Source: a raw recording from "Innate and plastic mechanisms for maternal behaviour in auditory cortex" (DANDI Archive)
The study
The authors image calcium in excitatory or inhibitory neurons of the auditory cortex of female mice while playing pure tones, recorded pup distress calls and calls morphed in tempo. They ask how much of the cortex's sensitivity to pup calls is innate, and how experience with pups and oxytocin shape it.

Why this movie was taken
It is one of many recordings, from a control group of pup-naive virgin females never co-housed with pups, imaged on three consecutive days to control for hearing calls under the microscope. This is mouse NV103 (C57BL/6), day 2, field R3. Prototypical calls (session labels 71b, j5b, 61f), with the most common interval between syllables, were played; sound times are not stored. One grey panel shows in vivo two-photon imaging of excitatory neurons; brightness reports a calcium indicator (not named) and rises with firing. Raw rate 3.9 frames per s; the clip covers 0 to 58.11 s, an excerpt from raw frames 797-1030 of 1220. A centred running mean of 7 frames (1.8 s) and 1.3 px smoothing blur fast events; the fine flicker is photon noise. Contrast is fixed; motion and bleaching are uncorrected. Scale, depth and orientation are not given. The excerpt was not chosen for its content and may be uneventful.

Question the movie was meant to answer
Does calcium in excitatory neurons of a pup-naive female change during playback of prototypical pup calls, and if so in which cells and when?

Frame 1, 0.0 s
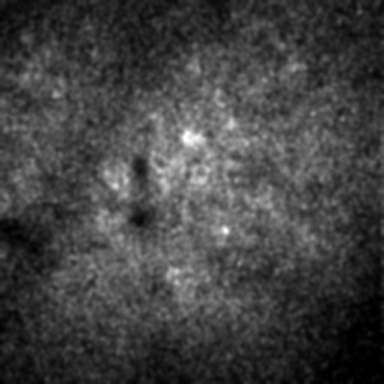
Excitatory neurons of the auditory cortex sit here in a living, pup-naive female, embedded in a felt of their own dendrites and axons. Sound reaches such cells through thalamic and local cortical synapses; when they spike, voltage-gated channels admit calcium, the indicator brightens within a fraction of a second, and the signal decays more slowly as calcium is pumped out and released from the dye. Local inhibition normally keeps this firing sparse, so a call may recruit only a few cells. The experiment asks whether pup calls at their natural tempo drive any of these neurons without maternal experience.

At the start the network looks mostly quiet. Several somata, including a pair near the centre, appear as dim rings around dark centres, as expected when the indicator is kept out of the nucleus, and diffuse neuropil glows between them. Two dark gaps beside the ring cells are probably blood vessels, which carry no indicator. One compact cell body above the rings is much brighter, and a small spot below them may be a process or part of a soma. Either could be firing, but strong expression or chronically high calcium would look the same in a single frame; a rise and decay would separate these.

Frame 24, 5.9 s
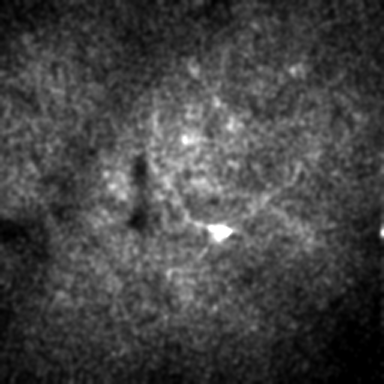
One neuron below the ring cells has just fired strongly, probably a burst. Its soma goes from a faint spot at 5.4 s to the brightest object in the field by 5.9 s, and several dendrites light up with it. Back-propagating spikes opening dendritic calcium channels would load soma and branches together like this. The vessel gaps stay in place, so a focus shift is an unlikely cause. The earlier spot was therefore probably this cell's soma or a proximal process, and it had already brightened by about a third from 2.0 to 3.6 s and faded again, probably weaker activity of the same cell. A profile at the very border of the tissue in view brightens almost together with the burst. It could be a second neuron, but it lies on exactly the same scan line, so an instrumental echo is possible.

One ring cell near the centre also fires, and clearly: its cytoplasm jumps about 40% above rest by 0.5 s, stays bright around a dark nucleus until 1.8 s, then decays to rest by about 3.3 s. The plateau is as long as the averaging window, so the brightest phase was really short, and the slower tail fits calcium being pumped out. The upper bright cell only dims slightly, so it could be decaying from earlier firing or drifting in focus. Activity is sparse, and without sound times neither transient alone can be tied to a call.

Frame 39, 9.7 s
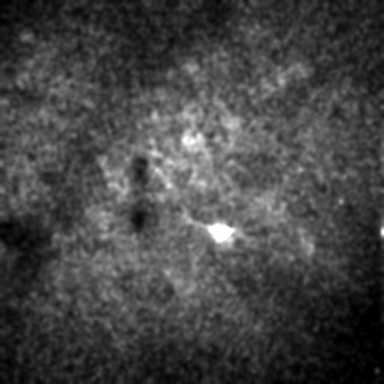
The neuron below the ring cells holds a high calcium load while its dendrites clear theirs. Its soma stays at the display ceiling throughout, longer than the averaging alone could stretch one brief event, so the high load is real. The thick dendrite running up toward the vessel gaps behaves differently: it is brightest from about 6.1 to 7.2 s and drops steeply by 7.9 s to a lower level that lasts. That bright phase is about as long as the averaging window, so the dendritic peak was probably brief, well under a second, and needs no further bursts to explain it. The finer branches on the other side are mostly lost by 9.2 s. Thin branches probably empty faster because they have more pumping membrane per volume, while the soma drains slowly or is topped up by further spikes; saturation hides which. Because the vessel gaps change little while the thick dendrite falls, clearance is the likelier cause.

Other structures may be active as well. A tiny spot far across the vessel is bright from about 6.1 to 7.7 s, perhaps a process, and a ring-like profile beside the upper gap brightens from about 7.4 to 9.2 s, although some movement could add to that. The profile at the tissue border stays bright with the burst. The upper bright cell shows no clear rise. One cell therefore dominates, whether call-driven or spontaneous.

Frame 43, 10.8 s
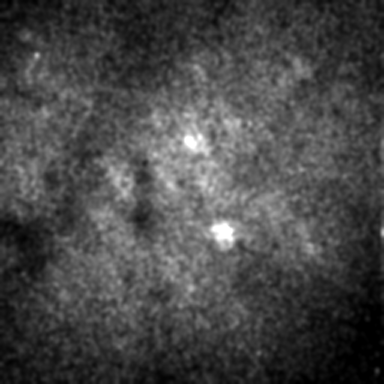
The tissue has probably shifted in depth and begun to slide sideways, so this interval shows a slightly different slice of the network more than a new round of firing. Structures that hold no indicator change along with the cells: the dark vessel gaps grow paler and less defined, while a ring-like profile becomes clearer beside the upper gap and a small spot appears far from the active neuron, near a faint thin process. The diffuse neuropil glow around them starts to rise over the same second. Calcium entry in one cell could not do all this; brain movement, perhaps from the mouse shifting its body, could.

The active neuron still carries a high calcium load, its soma near the display ceiling but lobed. The last stub of its dendrite is mostly gone by 10.2 s, too closely in step with the shift to count as pumping alone, unlike the larger dendritic fall near 7.5 s, when the vessel was steady. The upper cell becomes more compact and brighter, but refocusing could do that without spikes.

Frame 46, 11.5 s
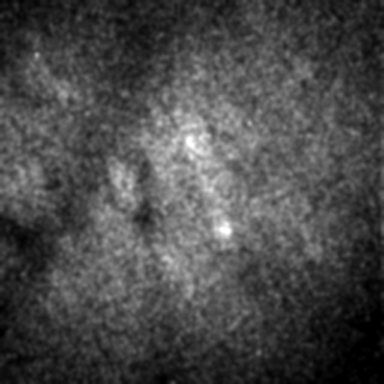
The active neuron loses most of its signal, but this probably mixes calcium clearance with more tissue movement. Its soma stays near the display ceiling until about 11.0 s, then shrinks through 11.3 s to a small, dimmer spot by 11.5 s. Pumps could have been lowering calcium unseen while the soma was saturated, so the fall becomes visible only now.

Clearance in one cell cannot explain the rest. The cortex slides sideways over the same seconds, and the view resembles its usual plane less and less. The upper cell dims too, changing from a compact spot to a partial ring, as if the plane now cuts its cytoplasm around the nucleus, and a faint round profile, probably a resting soma, emerges between the two cells. The neuropil glow also climbs, most of all around the bright cells. Activity in many fine processes could do that, but so could a cut through more densely labelled tissue, and the paler vessel favours the second.

The end of the five-second bright phase is therefore a poor measure of how long the neuron fired, although its onset came while the tissue was steady. No neighbour shows a clear new transient.

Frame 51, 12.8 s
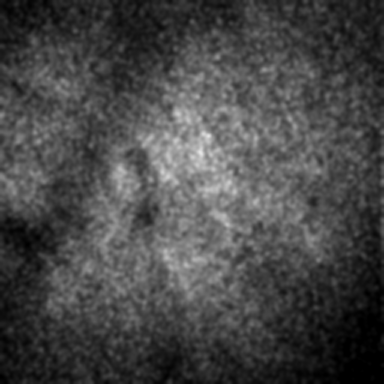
The two brightest neurons have probably moved largely out of the imaged slice, so their calcium can no longer be followed here. The cortex now lies furthest from its usual plane, displaced sideways by roughly a quarter of a soma width as well as in depth. The lower soma shrinks to a weak patch by 11.8 s and is unrecognisable by 12.0 s. Clearance may contribute, but extrusion alone should leave a dim resting soma, and only a faint slanted streak, perhaps a process, remains near its place. The upper cell breaks into uneven patches and blends into the neuropil by 12.8 s, while the faint round profile between them also fades. Over the same second the upper vessel gap opens into a dark hook, a change in a structure that carries no indicator.

The diffuse neuropil glow peaks near 11.8 s and then starts to fall, which follows the movement too closely to be read as a response to sound. A bright fleck near the upper cell at 12.5 s does not last, so no convincing new firing appears. The missing neurons may be silent or still active out of view.

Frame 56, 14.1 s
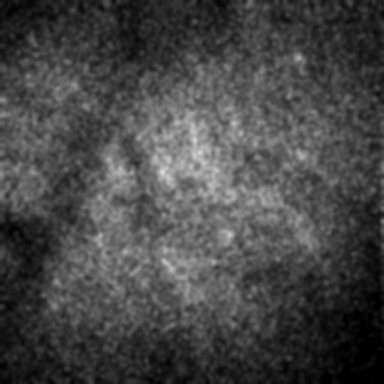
The cortex is still sliding through the imaging plane, now more gradually, and no neuron shows a convincing calcium transient. The hook-shaped upper vessel gap narrows and the lower one pales between about 13.3 and 14.1 s, while a small ring profile on the far side of the bright neuropil, probably a resting soma, blurs away. Vessel lumen and cell outline changing together again point to depth.

The slanted streak near the lost active neuron shortens over the same second into a compact spot. A dendrite cut first along its length and then across it would look like this, although the spot could also be another structure, or the edge of a soma coming into the plane. Another small spot, far out in the neuropil, emerges at about 13.6 s and persists. It could be local calcium entry in a process, but with the tissue moving, a dendrite entering the plane is likelier. The neuropil shows no general rise, so nothing here suggests a broad response to sound.

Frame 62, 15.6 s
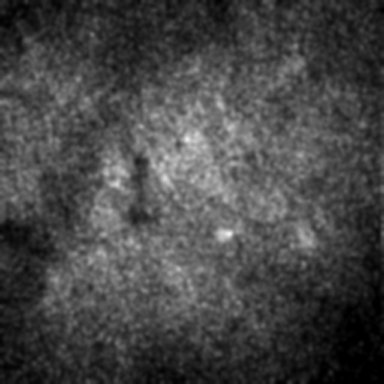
The cortex is probably still shifting through the imaging plane, and the one candidate for fresh calcium entry is the compact spot near the lost active neuron. It brightens from 14.1 to about 14.6 s and then stays bright. Much of the vessel sharpening comes later, around 15.1 s, so some of the spot's rise could be calcium in a process or soma edge. The running mean blurs this order, though, and a sustained level without decay fits a structure settling into focus equally well. It may be part of the earlier active neuron re-entering the plane, but no ring or branching tree confirms that.

The two vessel gaps now join through a narrow dark channel, suggesting that they are parts of one vessel. As they sharpen, a patch in the bright neuropil and another farther from the vessel, beyond the spot, become more distinct, while the far spot noted at 13.6 s spreads into haze. These mixed gains and losses favour movement over a shared response to sound.

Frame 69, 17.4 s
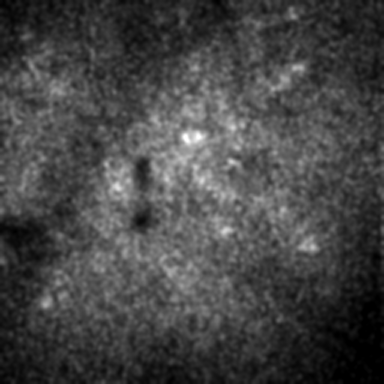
The tissue is probably still shifting in depth, bringing in parts of other neurons, although the cell patch in the bright neuropil could also be taking in calcium. That patch tightens and brightens mostly between about 16.1 and 16.9 s, then holds as two adjoining lobes. It may be the upper bright cell returning, its lobes being cytoplasm beside the nucleus, but no full ring confirms this.

The channel joining the vessel gaps fills in over the same period, leaving two separate dark gaps, and a slanted process far beyond the patch, probably a dendrite, becomes sharper. Another small spot appears at the opposite edge of the neuropil. Since the lumen changes alongside the cells, refocusing remains the simpler explanation.

The compact spot dims by about a seventh between 15.4 and 16.4 s while it narrows and moves slightly, then holds its level. It now sits where the small spot lay at the start, at the place of the early burst, so it is probably part of that neuron. A short dimming that levels off fits a new cut through it better than a long calcium decay, though some clearance could contribute. The neuropil shows no general rise.

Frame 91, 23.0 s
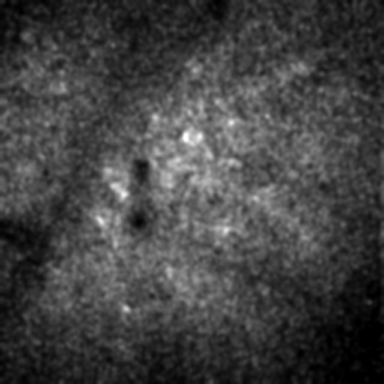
The cell in the bright neuropil is probably one soma sampled at slightly different depths, with no clear sign of a new burst. Its two lobes open into a partial ring by 18.4 s, dim at 19.2 s, return brighter at 20.2 to 22.0 s, and form a nearly complete ring around a dark centre by 23.0 s. That supports my earlier reading of cytoplasm around an indicator-free nucleus. The recovery near 20 s could include modest calcium entry, but the vessel changes over the same seconds: its two gaps rejoin through a dark channel, then separate again by about 21 to 22 s.

Across the vessel, a hazy patch sharpens from about 21.2 s into a short slanted streak, probably a dendrite entering the plane. From 22.3 s a second streak beside the lower gap and a small spot much farther out brighten within half a second of each other. Two separated structures rising together could be parts of one active neurite, though a shift that brought both into focus would look alike. The distant slanted process fades meanwhile. The neuropil shows no general rise, so a shared response to calls remains unsupported.

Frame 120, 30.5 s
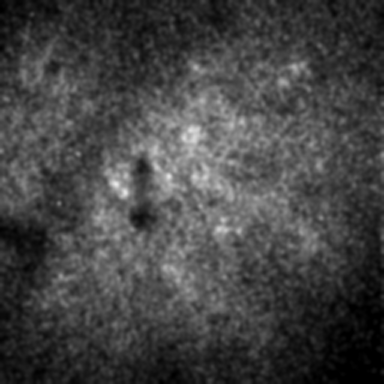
The network stays mostly quiet, and the small changes in its cells look more like slow depth drift than a volley of firing. The second streak beside the vessel and the far spot that rose with it both fade to their earlier level by about 24.6 s. Their shared rise and fall, with little change in the vessel, makes brief activity in one neurite plausible, but does not exclude a short shift.

The soma in the bright neuropil loses its ring by 25.6 s, becoming a short bright band. It dims at 26.6 s, regains a bright base at 27.9 s and ends as a dim, fuzzy ring. A calcium transient should rise fast and decay without redrawing the cell, so these shape changes suggest different cuts through its cytoplasm. The first streak across the vessel likewise spreads into a patch by 25.6 to 26.6 s, then is a streak again by 29.2 s, which fits a dendrite moving in and out of the plane.

The compact spot at the early neuron's place is bright at 26.6 and 29.2 s, but a faint streak at 25.6 s and split at 30.5 s. Brief activity is possible, yet the changing shape favours movement. The neuropil shows no general rise.

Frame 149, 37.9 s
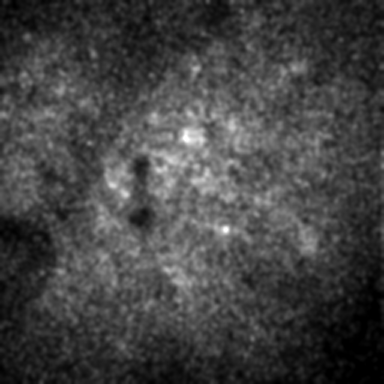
The ring cell that fired at about 1.0 s fires again, with nearly the same size. At 30.5 s its soma is a faint, broken ring; by 31.0 s its cytoplasm is bright around a dark nucleus, it holds about 45% above rest until 32.5 s, and it decays to rest by about 34.6 s. Fast onset, slow tail and the same outline as before make a calcium transient likely, and the vessel gaps hardly change. A small spot farther into the neuropil brightens with it, perhaps a process of this or another cell. The neuropil also rises by roughly 2 to 10% right across the field. That could be a weak, widespread input, but the cortex slides slightly sideways at this moment, so movement may explain it.

The upper soma and the compact spot at the early neuron's place stay bright from about 34.3 to 37.9 s. Repeated firing could hold calcium up, but structures settling into focus fit as well. The second streak beside the lower vessel gap and the far spot, the pair last bright near 23 s, brighten together again at about 35.3 s and are nearly gone by 36.6 s. Recurrence of the same pair strengthens the case for one intermittently active neurite, without excluding a repeated small shift.

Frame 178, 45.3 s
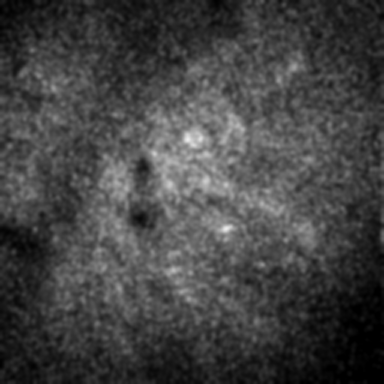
The same ring cell, between the upper soma and the compact spot, fires a third time, about 10.3 s after its previous transient. Its place holds only a faint patch at 40.4 s. It begins to brighten at 41.0 s and from 41.5 to 42.8 s shows bright cytoplasm around an indicator-free nucleus, with a process curving past a dark pocket, perhaps an unlabelled cell or small vessel. It stands nearly 50% above rest, then falls to a weak patch by 43.5 s. The vessel gaps and upper soma change little, the cortex hardly moves, and the surrounding neuropil does not rise generally, so calcium entry in this one cell is the best reading. The outline and size match the events at about 1.0 and 31.7 s. The 10.3 s gap is also one third of the gap between those two, as if something periodic, such as a sound repeated on a fixed cycle, drives the cell; three events cannot prove it.

After 44.0 s movement probably dominates: the upper soma dims into a small ring, the streak across the vessel dissolves and the compact spot lengthens, as if cut differently.

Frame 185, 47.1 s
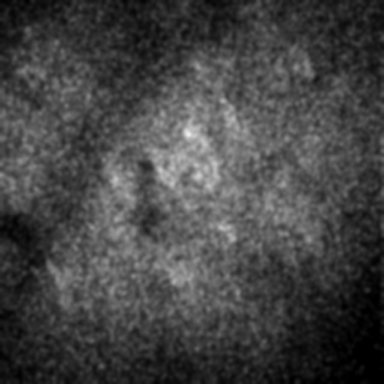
The cortex probably moves in depth again, and no neuron shows a convincing calcium transient. The upper soma's small ring dissolves into the neuropil by 46.1 s, and a compact bright patch sits near its place by 47.1 s. That patch could include new calcium entry, but it is more likely another cut through the cell's cytoplasm or a neighbouring process. The compact spot near the lost neuron stays bright until 46.1 s, then by 46.6 s breaks into a dimmer, bent pair of fragments. Calcium pumping should dim a process without reshaping it.

The vessel supports movement: its lower gap pales and spreads, and a dark channel rejoins the two gaps. By 46.6 s a slanted streak, probably a dendrite, also appears at the far edge of the tissue. Beside the vessel, curved bands around darker interiors emerge by 47.1 s, perhaps resting somata like the initial ring cells, though I cannot match them. The neuropil shows no general rise, so there is still no sign of a shared response to calls.

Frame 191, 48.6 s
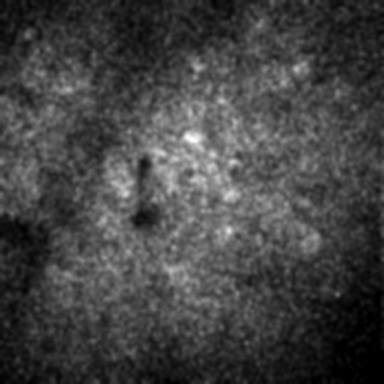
The cortex probably finishes its latest movement and settles, so the cells and vessel sharpen together without clear evidence of a new burst. The lower vessel gap darkens and tightens mainly between 47.4 and 48.1 s, and the channel to the upper gap becomes crisp. Because the running mean mixes depths while tissue moves, some of this sharpening may simply mean the brain has become steadier.

The compact patch near the upper soma brightens over nearly the same period, from about 47.6 to 48.4 s, then flattens slightly while staying bright. It could include calcium entry, but cytoplasm coming into focus explains it as well. Near the lost neuron, the bent fragments gather into a compact spot by 48.4 s, supporting a process being cut differently rather than dimmed by calcium pumping. Farther out, a faint ring appears by 48.1 to 48.4 s, probably a resting soma with an indicator-free nucleus, while the slanted streak at the tissue's far edge fades. These mixed gains and losses do not resemble a shared response to calls.

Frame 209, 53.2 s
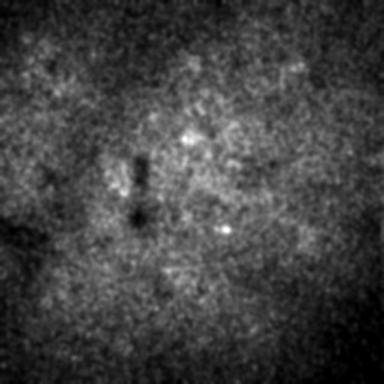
The central ring cell may fire weakly again, about 10.2 s after its last clear transient. From 51.2 to 52.7 s its place brightens by roughly 13%, about a third of its earlier responses, and a faint ring with one bright edge appears before fading by 53.2 s. The vessel gaps are nearly steady by then, and the timing continues the earlier spacing, but the event is small and its outline indistinct, so a slightly different cut through the cell remains possible.

Before that the cortex probably drifts in depth, mostly between about 50.2 and 50.9 s. The upper cell's compact patch becomes a dimmer, lobed profile and the small spot between it and the early neuron's place, which peaked near 49.7 s, disappears. The slanted streak beside the lower vessel gap and the far spot that has twice brightened with it are both moderately bright near 50.4 s and fade by 52.0 s. Because the drift comes at the same time, this weaker pairing says less about activity. The distant resting soma loses its ring, leaving a faint patch.

The compact spot at the early neuron's place is dim at 49.4 to 50.2 s, climbs from 50.9 s and is the brightest point by 53.2 s. It may be active, but could equally be better aligned with the plane. The neuropil shows no general rise.

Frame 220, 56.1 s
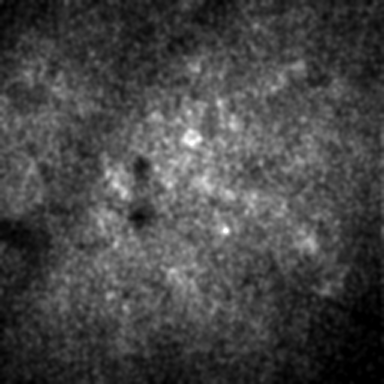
The upper neuron is probably being cut closer to its middle as the cortex drifts slowly in depth, with no clear sign of a new burst. Its bright patch dims slightly by 54.3 to 54.8 s, then opens between 55.0 and 56.1 s into a small, nearly complete ring, as expected of cytoplasm around an indicator-free nucleus. This makes the neighbouring process I allowed at 47.1 s less likely. The ring's brightness could include modest calcium entry, but the upper vessel gap shortens and rounds over the same seconds, and a dark pocket opens beside the soma, perhaps an unlabelled cell or small vessel.

The compact spot near the lost neuron sheds its side tail by 53.8 s, as the thin process farther out fades. Thin branches can clear calcium quickly, but this joint loss favours movement. The spot dims slightly, then stays compact and bright, without the decay expected after one brief transient. The neuropil shows no general rise, so a shared response to calls remains unsupported.

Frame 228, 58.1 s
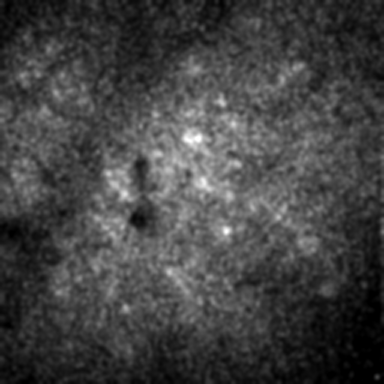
Two thin processes on the near side of the lower vessel gap brighten together for the fourth time, and this is their strongest rise. The short streak beside the vessel and the compact spot farther out climb from 56.1 s, peak near 57.3 s and have fallen to roughly half by 58.1 s. They are the structures that paired near 23, 35 and, more weakly, 50 s, so they could be parts of one intermittently active dendrite or axon. The running mean can stretch an event of a few raw frames to about this length, so a quick jerk that brought both into the plane still fits. Another spot at the far side of the tissue brightens at the same time, and the neuropil rises by about 3 to 8% over most of the field. Wider network activity could do this, but the cells are also being recut.

Slower changes point to movement: the upper soma's ring becomes two bright lobes, a dark channel nearly rejoins the vessel gaps, and a slanted process, probably a dendrite, sharpens by 58.1 s. The compact spot at the early neuron's place stays fairly bright.

Over the clip, one neuron burst strongly once, and the central ring cell gave three clear transients and perhaps a fourth on a spacing close to 10.3 s. That regularity suggests a repeated stimulus, although without sound times it cannot be assigned to a pup call.

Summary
Excitatory neurons of the auditory cortex receive sound-driven input through thalamic and local synapses; spikes admit calcium, which brightens the indicator, and pumps then clear it. Local inhibition usually keeps such firing sparse, and activity here also looked sparse. One ring cell near the centre fired three similar, brief transients, 40 to 50% above rest, at about 1.0, 31.7 and 42.0 s, and perhaps a weak fourth at 52.2 s. Between 5.4 and 5.9 s another neuron lit up with its dendrites, probably in a burst. Its soma stayed near the display ceiling until about 11 s, and its dimming by 12 s mixed clearance with tissue movement. Two thin processes brightened together near 23, 35 and 57 s, and weakly near 50 s, by activity or movement.

Depth drift and sideways sliding explained many other changes, mainly around 10 to 14 s and 45 to 48 s. The vessel gaps, upper cell and compact spot look similar at 0.0 and 58.1 s, so the cortex returned close to its starting plane. The neuropil rose widely by up to about 16% near 12 s and by 2 to 10% near 31.7 and 57 s; movement accompanied the first two, so none is clear evidence of a population response.

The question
Yes, calcium rose in excitatory neurons of this pup-naive female, and one cell probably responded to a repeated stimulus. The ring cell's events fall on a cycle of about 10.26 s (40 raw frames). On that cycle it responded clearly in three of the six turns in the clip (1.0, 31.7 and 42.0 s) and weakly at 52.2 s. It was silent at 21.5 s, and at 11.3 s the tissue was moving, so that turn cannot be judged. In a second recording of the same field on the same day, also with pup calls, the cell fired on the same cycle and at the same point in it. In another pup-naive mouse hearing prototypical calls, the whole-field signal peaked at that point too. The recordings compared have lengths that also fit 40-frame trials. Spontaneous firing would hardly keep this timing.

Because sound times are not stored, I infer rather than see that the calls are the stimulus; a click or another event locked to each trial could also drive the cell. The large burst at 5.4 s does not fall at this point in the cycle and is probably spontaneous or a late response. Movement also hides cells, and the running mean could bury small responses, so apparent silence elsewhere does not show insensitivity. Other work reports that pup ultrasonic calls recruit some auditory cortical neurons in naive females, and more in mothers (PMC5830453), while time-locked responses in left auditory cortex have been described as absent in naive virgins (PMC13321355). A single reliable cell fits a sparse response before experience.

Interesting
1. The ring cell responded on some turns of the cycle and not others. Different calls in the set, adaptation or arousal could decide which. The shared timing is fairly secure, the reason for failures a guess. Stored sound times with call identity, and silent trials, would separate these.

2. The burst neuron's dendrites filled with its soma, but the thick dendrite peaked briefly, from about 6.1 to 7.2 s in the averaged record, while the soma stayed bright for over five seconds. Faster clearance in thin branches would do this, and a dendritic calcium spike could have added to the peak. The difference is fairly secure, because the vessel was steady at the time; its cause is not. Faster imaging without saturation, with electrical recording, would test it.

3. The upper neuron is bright at 0.0, 23.0 and 58.1 s, and equally bright in the second recording of this field. That favours strong expression or high resting calcium over a single bout of firing, yet its ring shows an indicator-free nucleus at times. A calcium-independent second fluorophore, or silencing the cell, would separate these.

